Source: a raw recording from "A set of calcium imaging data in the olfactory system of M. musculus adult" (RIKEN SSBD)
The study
In vivo two-photon GCaMP imaging of olfactory sensory neurons, their axon terminals in bulb glomeruli, and mitral/tufted cells. Activity is compared during nasal airflow (natural breathing, artificial sniffing or continuous flow) and during odors at several dilutions.

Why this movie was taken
It is one trial of a valeraldehyde/benzaldehyde series comparing continuous with periodic airflow. It films mitral/tufted cells of the olfactory bulb (dendrites in glomeruli, inferred). Odor (valeraldehyde 1:100) and continuous airflow are inferred from file labels; the odor itself may be pulsed. Stimulus times are not recorded; onset near 54 s is inferred from other trials, offset is unknown. GCaMP variant and genotype are not given. Both panels show the same 509 x 24 µm strip (0.66 µm per pixel, enlarged 3x). Top: fluorescence, gray, fixed contrast, lightly smoothed. Bottom: dF/F against the 47-52 s mean, 4 µm blur: black no change, red +30%, yellow +80%, white +150% or more, blue -25%, cyan -50%. Detector offset is not subtracted, and motion and bleaching are not corrected. 207 frames, each the mean of 3 scans, 0.106 s apart, cover 47.0-68.8 s of a 76 s recording. The recording was not chosen for what it shows and may be uneventful.

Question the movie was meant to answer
Does fluorescence along the strip change around odor delivery under continuous airflow, and if so where, when and in which direction?

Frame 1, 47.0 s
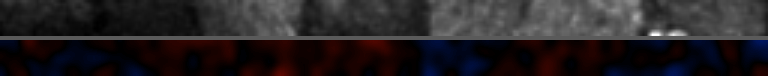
Mitral and tufted cells are the output neurons of the olfactory bulb. Each typically sends one apical dendrite into a single glomerulus, where its tuft receives glutamate from the axons of sensory neurons sharing one odorant receptor. Spikes and synaptic input let calcium into the tuft, and GCaMP reports this as brighter fluorescence. Periglomerular and short-axon cells can inhibit the same circuit, so an odor may excite one glomerulus and suppress another. Breathing normally delivers odor in pulses, and sensory neurons also respond to airflow itself. Continuous flow removes much of that rhythm, so this trial asks how the output cells respond to valeraldehyde, an aldehyde that usually recruits dorsal glomeruli, without it.

The cells are now in their pre-odor state, about 7 s before the inferred onset. Resting fluorescence differs between neighboring stretches, which are probably separate glomerular neuropils with different indicator content or resting calcium. Their abrupt borders are slanted in places and shift together with the tissue between trials of this series, so they are more likely glomerular edges than seams between joined scan fields. Two compact bright spots may be cell bodies or autofluorescent material. Only faint, mixed rises and dips depart from baseline, with no stretch clearly activated. Since this frame belongs to the reference period, near-zero change is partly built in and does not prove that the cells are silent.

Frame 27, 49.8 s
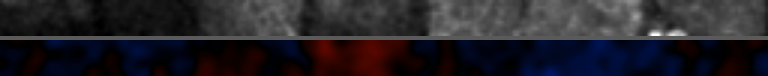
The output cells are still in their resting state before the odor, and no stretch of the strip enters a lasting rise or fall. Small fluctuations do continue, and they fill whole stretches at once. The bright neuropil beside the compact spots is slightly up near 48 s and again at 48.6-48.7 s, then drifts slightly below baseline by 49.8 s, while the dim stretch in the middle alternates between weak dips and weak rises and is up now. Averaged over a stretch, all stay within about 10%.

This shared flicker fits glomerular organization. In the stretches from the moderately bright neuropil to the compact spots, the two halves of one glomerulus rise and fall together while neighboring glomeruli mostly do not, which neither detector noise nor movement of the whole strip would produce. Sister mitral and tufted tufts share sensory input and are electrically coupled, so spontaneous or residual airflow-driven input could move them as a unit. No regular rhythm stands out. This flicker sets the level an odor response must clearly exceed and outlast.

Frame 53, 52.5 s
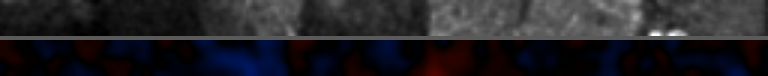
The output cells still show no odor-like response, and their calcium signal keeps wandering weakly around baseline. The dim middle stretch goes on alternating: it dips around 50.0 s and 50.4 s, is weakly up at 50.6-50.8 s, and stays mostly slightly low from 51.0 to 52.1 s before returning to mixed at 52.5 s. Near 51.7 s the moderately bright neuropil next to it dips by about 12%, its deepest pre-odor fall, while the part of the large bright neuropil nearest the compact spots slips by about 6% and other stretches barely change. The near edge of the large bright neuropil turns faintly up at 52.5 s.

The dip belongs mainly to one presumed glomerulus, so its own tonic input or local inhibition may have shifted briefly; a change common to the whole strip, such as a focus shift, would not favor it so strongly. It recovers within a few tenths of a second and is not evidence of odor suppression. The current frame lies just outside the reference period, and its near-baseline level therefore better supports a quiet pre-odor state.

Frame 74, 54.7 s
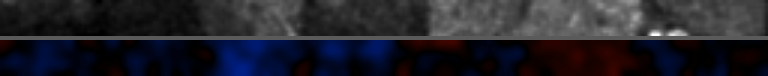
The output cells have now passed the inferred odor onset near 54 s, but no stretch of the strip yet shows a response that exceeds the earlier flicker. The large bright neuropil beside the compact spots dips weakly at 54.0 s; its half nearest the spots stays low at 54.4 s and turns slightly above baseline at 54.7 s. That reversal could be the foot of an excitatory response, but it is a single weak frame and needs to persist and grow.

The moderately bright neuropil is low again, as at 52.5-52.9 s, after nearly recovering at 53.2-53.6 s. Because this dip predates the inferred onset and comes and goes, odor-evoked inhibition is a poor explanation; slow drift in focus or resting calcium is as likely.

Silence this early does not rule out a response. Odor must still reach and cross the mucus, and sensory neurons need their cAMP cascade to fire before tufts receive glutamate. The true onset may also be later.

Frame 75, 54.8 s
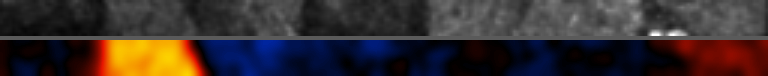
The output cells of one presumed glomerulus have switched on abruptly. Their dim neuropil, on the far side of the moderately bright neuropil from the dim middle stretch, goes from near baseline to roughly +60-75% within about 0.1 s. This is well above the earlier flicker, and the raw fluorescence also brightens. Nearly the whole stretch rises together and its neighbors do not, which argues against tissue movement and fits many tufts sharing one receptor's input. The sharp, slanting edge of the rise marks the glomerular border.

Convergent sensory axons probably released glutamate in a synchronous volley that drove a burst in mitral and tufted cells. The timing, about 0.8 s after the inferred onset, suits odor, though a spontaneous or airflow-driven burst remains possible until the rise proves lasting.

The end stretch beyond the compact spots also turns up, by about 13%. Before this it never moved more than about 3%, so this is probably a second, smaller response beginning in the same 0.1 s. The faint rise in the large bright neuropil at 54.7 s has gone, so it was probably not the foot of a response.

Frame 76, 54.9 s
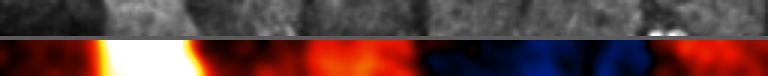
The odor-driven-looking response is spreading to more output cells, in a staggered order. Tufts in the first glomerulus have climbed past +150% in about 0.1 s, where the display saturates, so their true level is hidden. The dim middle stretch, slightly below baseline a frame ago, is now up about 35% along most of its length, and its raw signal brightens too. The end stretch beyond the compact spots has strengthened to about 25%, supporting the tentative second response.

The moderately bright neuropil and the far end stretch leave baseline in this same frame, at about +10% and +8%. Both steps exceed their usual flicker from frame to frame, so their tufts are probably also being recruited, although out-of-focus light from active neighbors could add to rises this small.

Near-simultaneous activation of separated stretches makes an isolated spontaneous burst unlikely and points to a shared stimulus, probably odor, though an airflow change is not excluded. The lead of the first glomerulus may reflect receptor affinity: better-matched sensory neurons generally reach threshold sooner and drive their tufts harder.

The large bright neuropil stays slightly below baseline, within earlier flicker, so this is selectivity, not clear inhibition.

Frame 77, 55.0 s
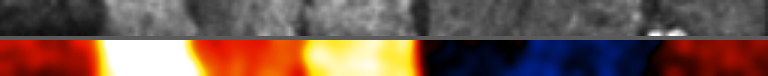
The output cells of four neighboring presumed glomeruli are now all responding. The moderately bright neuropil climbs to about +40%, the far end stretch to about +20% and the dim middle stretch to about +100-140%, while the first glomerulus stays saturated. These three left baseline in the same 0.1 s frame and climb together; the middle stretch looks ahead only because its change is larger. The resolvable order is therefore the first glomerulus, then the other three about 0.1 s later, as expected if its sensory neurons reach threshold first.

A wave spreading from neighbor to neighbor is unlikely, because the end stretch beyond the compact spots rose with the first glomerulus although the silent large bright neuropil lies between it and the other responders. The moderately bright stretch rises along its whole length, which favors its own input over light leaking from its neighbors, though some leakage could contribute.

The end stretch falls back to about 15%, so its tufts probably received one brief volley that is already being cut short, by inhibition or by falling input. A repeat trial of this odor shows the same early transient, which makes movement an unlikely cause. The large bright neuropil remains slightly low, still not clear inhibition.

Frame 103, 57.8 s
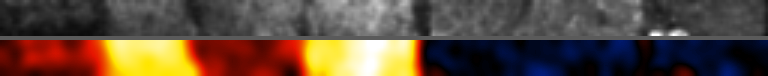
The responding output cells are driven in fast, regular waves, about one every 0.6 s. All four linked stretches peak near 55.2, 55.7, 56.4, 57.0 and 57.5 s and sag in between, and at 57.8 s they are falling from the fifth peak. The first glomerulus and the dim middle stretch saturate at each peak and drop to roughly +80-105% in the troughs, while the moderately bright neuropil swings between about +45% and +15%.

The shared rhythm means that sensory axons of several receptor types release glutamate in common volleys. Pulsed odor is the likeliest pacemaker: the interval equals the 0.6 s artificial-sniff cycle of the companion periodic-flow trials, and no such rhythm stood out here before the odor. Residual breathing is less likely. Calcium clearance, perhaps helped by feedback inhibition, ends each wave.

The far end stretch builds from wave to wave, from about +23% to +44%, strongest at a spot away from its active neighbor, which makes its own input likelier than leaked light. The moderately bright neuropil instead starts to weaken.

The end stretch beyond the compact spots is back at baseline by 55.4 s although the pulses continue, so its tufts answered only the onset. The large bright neuropil only flickers, so neither excitation nor inhibition is established there.

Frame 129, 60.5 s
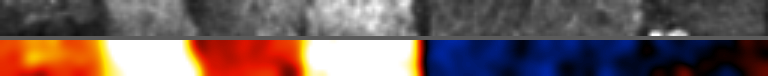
The responding output cells keep following the 0.6 s drive, five more times in this interval, on top of a sustained elevation. All four linked stretches peak near 58.2, 58.8, 59.4, 60.0 and 60.5 s. The two strongest fall only to about +75-90% in the troughs, probably because calcium and GCaMP have too little time to recover before the next volley.

The stretches adapt differently. The moderately bright neuropil weakens, its peaks falling from about +38% to +28% and its troughs from about +7-11% to +4%, whereas the far end stretch holds near +45%. Some glomeruli therefore keep their drive while another loses part of it, through sensory adaptation or growing inhibition. Other work also found adapting and facilitating glutamate input to mitral and tufted cells, depending on glomerulus and odor (PMC8059884). The dim middle stretch and the moderately bright neuropil trail the first glomerulus by about 0.05 s in each cycle, as if weaker input takes longer to reach threshold.

The large bright neuropil sinks slowly to about 5-10% below rest. Lateral inhibition could explain this, as could bleaching or focus drift, especially since it creeps down gradually and does not switch with the odor.

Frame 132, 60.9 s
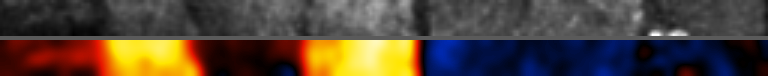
The responding output cells are relaxing after another wave, so far no more deeply than after the earlier ones. From the 60.5 s peak the four linked stretches ease at 60.7 s and fall by 60.9 s. The first glomerulus and dim middle stretch drop from saturation to roughly +80-90%, the far end stretch from about +47% to +13%, and the moderately bright neuropil from about +27% to nearly baseline.

Sensory axons have probably paused their glutamate release, letting tufts pump calcium out; feedback inhibition may hasten the stop. The size and speed match previous troughs, each reached about 0.3-0.4 s after a peak, so this could be a normal gap between pulses or the end of the odor. The next wave is due at about 61.1-61.2 s and will tell.

The moderately bright neuropil empties while both neighbors remain strongly active, so leaked light contributes little to its signal. The large bright neuropil stays slightly low without clearly following the fall, which weakens wave-by-wave lateral inhibition and argues against a focus shift across the whole strip.

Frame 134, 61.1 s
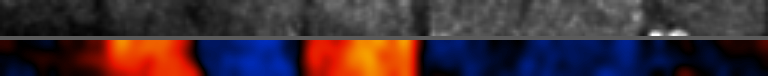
The output cells are shutting down more deeply than in any earlier trough, and the wave due at about this time is not starting. The first glomerulus and dim middle stretch roughly halve in 0.2 s, to about +37% and +44%, well below the +75-90% of earlier troughs. The far end stretch is almost at baseline. Sensory drive has probably been withdrawn, which makes odor offset likely, though one late pulse is not excluded.

The moderately bright neuropil passes through baseline to about -13% along most of its length, while both neighbors remain raised. Its tufts therefore held some calcium at rest, from tonic firing that has now fallen. Loss of tonic sensory drive or periglomerular inhibition after the burst could do this while calcium pumps clear the rest. However, this stretch also dipped before the odor, and the large bright neuropil is similarly low, so drift or bleaching could have exposed a lowered baseline.

The strongest tufts lose their signal with a time constant of about 0.3-0.4 s. With pulses only 0.6 s apart, slow clearance alone could have kept their earlier troughs high, without any input between pulses.

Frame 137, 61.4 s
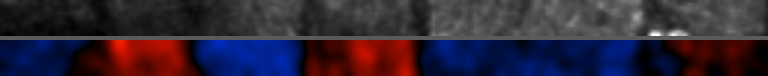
The output cells that responded are finishing their shutdown, and the fall is now slowing as they approach rest. Tufts in the first glomerulus decline to about +15-20% and the dim middle stretch to about +15%, each successive step smaller. This is what calcium pumping and GCaMP unbinding would produce once sensory axons stop releasing glutamate. The middle stretch clears unevenly: the part beside the moderately bright neuropil nears baseline first, while its center and opposite edge stay raised, perhaps because individual tufts differ in firing or calcium clearance.

The far end stretch now crosses to about -6%, a shallow undershoot. The moderately bright neuropil deepens to about -18% at 61.3 s, then eases slightly. Falling below rest as a burst ends suggests inhibition or loss of tonic drive, but the large bright neuropil, a non-responder, also remains low, so a drifting baseline may contribute.

The wave due at about 61.2 s did not come, which favors odor offset. At the same time the end stretch beyond the compact spots steps up from baseline to about +6%. That is twice its largest pre-odor flicker and may be the start of a rise as the odor ends, perhaps by release from inhibition; it must last to count.

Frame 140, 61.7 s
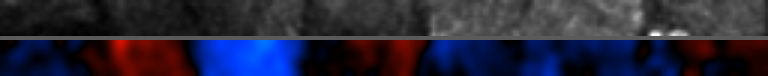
The output cells of the moderately bright neuropil are now being pushed well below their resting calcium, while the other responders settle near rest. This stretch sinks step by step from about -15% to about -26% in 0.3 s, along nearly its whole length, and its raw fluorescence dims. That exceeds its deepest pre-odor dip, about -12%. Neither neighbor falls below baseline and the large bright neuropil does not deepen, so bleaching or strip-wide drift is a poor explanation for most of it; the easing I noted at 61.4 s was only flicker.

Resting tufts probably held some calcium from tonic, perhaps airflow-driven, firing. In companion periodic-flow trials this same glomerulus follows each artificial sniff even without odor, so it does receive airflow-driven input. Periglomerular inhibition, or sensory axons falling silent after the burst, could remove that drive while pumps keep clearing calcium.

The first glomerulus lingers near +10% and the middle stretch fades to about +4%, whereas the far end stretch's shallow undershoot eases slightly. Post-burst suppression therefore differs between presumed glomeruli. One pulse has clearly been missed and the next, due about now, is not appearing, so odor offset is probable.

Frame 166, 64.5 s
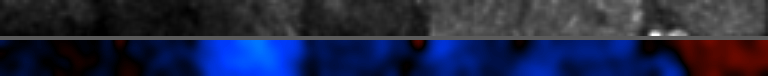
The output cells have stopped responding, and one presumed glomerulus stays suppressed. Waves had come every 0.6 s, yet none is seen in about 4 s, some six missed cycles, so odor drive has almost certainly ended. The first glomerulus settles to baseline by about 62.7 s; a small spot at one edge clears last, at about 64.6 s, perhaps a few tufts still firing or slow to extrude calcium.

The moderately bright neuropil holds near -25% for almost 3 s. Calcium that merely overshot should begin to recover, so its tonic drive is probably still reduced. A repeat trial shows the same fall to about -22% while its large bright neuropil stays within about 4% of rest, so the suppression does not need drift, although here the large bright neuropil lies about 10% low and drift may add several percent.

The end stretch beyond the compact spots has risen to about +10%, having stepped up as the other responses ended. The repeat trial shows the same rise after its own last wave. That fits tufts regaining drive when the odor stops: in companion periodic-flow trials this glomerulus follows the sniffs strongly and sinks during valeraldehyde.

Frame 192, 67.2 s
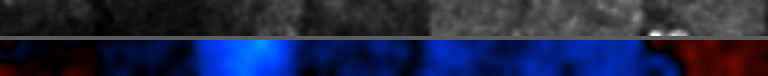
The output cells remain at rest after the odor, and one presumed glomerulus is still suppressed. No wave has appeared for about 6 s, roughly ten of the earlier intervals, so odor drive has ended. The moderately bright neuropil stays near -25%, with at most a slow, slight recovery. Calcium elsewhere fell within tenths of a second, so this plateau probably reflects a continuing loss of tonic drive. Sensory axons adapted by the odor could leave the tufts with less airflow-driven input, or periglomerular inhibition could outlast the burst. In other work, suppressed mitral and tufted calcium signals nearly always came with reduced glutamate input (PMC8059884), which favors the first, but calcium imaging of the output cells cannot separate these.

The first glomerulus, dim middle stretch and large bright neuropil remain slightly low, compatible with modest drift. The end stretch keeps its rise of about 10%, filling the neuropil up to a curved border beside the compact spots. A compact spot dims slightly, so a small focus shift is probably present, but it cannot easily explain a rise that began as the odor response ended and recurs in repeat valeraldehyde trials. A lasting increase in this glomerulus's tonic activity is more likely.

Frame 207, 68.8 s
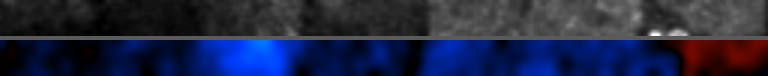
The output cells stay at rest to the end of the movie, with no wave for about 8 s, and the moderately bright neuropil is still suppressed about 7 s after it first sank. Both its halves hold near -20 to -25% and flicker together, briefly reaching about -15 to -20% at 68.4-68.5 s, so any recovery is slow and incomplete. The large bright neuropil stays roughly 10-12% low without recovering. Drift may account for part of the dip here, but a repeat trial shows nearly the same suppression with little drift, so most of it probably reflects lost tonic drive, from adapted sensory axons or lasting inhibition.

The end stretch keeps its rise of about 10%, bounded by the same curved border, as expected if that glomerulus gained tonic activity when the odor ended.

Overall, four presumed glomeruli were excited from 54.8 to about 61 s, following ten shared waves 0.6 s apart; one then fell clearly below rest. A fifth gave a brief onset response and rose when the odor stopped. Under the same continuous flow, benzaldehyde trials recruit a different pattern, including part of the large bright neuropil that is silent here, so odor identity, not airflow alone, selected the responders.

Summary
Mitral and tufted cells carry the olfactory bulb's output. Their tufts receive glutamate from sensory axons in glomeruli and are restrained by local inhibitory cells; GCaMP reports the resulting calcium. From 47.0 to 54.7 s the tufts stayed near rest, with weak flicker that mostly belonged to single glomeruli. At 54.8 s one presumed glomerulus switched on within about 0.1 s; the dim middle stretch, the moderately bright neuropil and the far end stretch followed together at 54.9 s. These four then rose and fell in ten shared waves 0.6 s apart until about 60.6 s, probably because pulsed odor made sensory axons release glutamate in volleys. The moderately bright neuropil weakened during the series while the far end stretch grew, then held. They shut down together from 60.9 s, and most neared rest by 61.7 s. The moderately bright neuropil instead sank to about -25% and stayed low to 68.8 s. The end stretch beyond the compact spots gave a brief onset transient (up to about 25%), fell silent, then rose by about 10% from 61.4 s. The large bright neuropil never clearly responded.

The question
Mostly answered. Fluorescence changes in both directions and selectively. Four adjoining stretches rise from 54.8 to about 61 s (54.9 and 60.5 s), two of them beyond +150%. The moderately bright neuropil then falls below rest (61.4 s, deeper by 61.7 s, still low at 68.8 s), and the end stretch rises (61.4 s onward). A repeat trial shows the same onset pattern, waves, suppression and late rise. The large bright neuropil's 10-12% decline is much smaller in the repeat, so it is probably drift or bleaching. Benzaldehyde under the same flow recruits a different set, so the responders depend on odor identity. Valve times are unrecorded and no odor-free trial was examined, so exact latency and any interaction between odor and airflow remain open.

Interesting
1. Responders followed ten waves at 0.6 s despite supposedly continuous flow. The interval equals the artificial-sniff cycle of the companion periodic trials, so pulsed odor probably paced them. The rhythm is certain, its source inferred. Record valve timing and respiration, and vary the pulse rate.

2. One excited glomerulus stayed below rest for about 7 s, and a repeat trial shows the same. It follows airflow in periodic trials, so lost tonic airflow drive, through adapted sensory axons, is plausible; lasting periglomerular inhibition is the alternative. I am confident of the dip, less of its cause. Image sensory terminals and output tufts together, and block GABA receptors locally.

3. The end stretch answered only odor onset and then rose at offset, in both continuous valeraldehyde trials. In periodic trials it follows the sniffs and sinks during the odor, so valeraldehyde may suppress its airflow drive and leave a rebound. Confidence is moderate, because the change is small and focus was not corrected. Repeat with a calcium-insensitive marker and several odor durations.

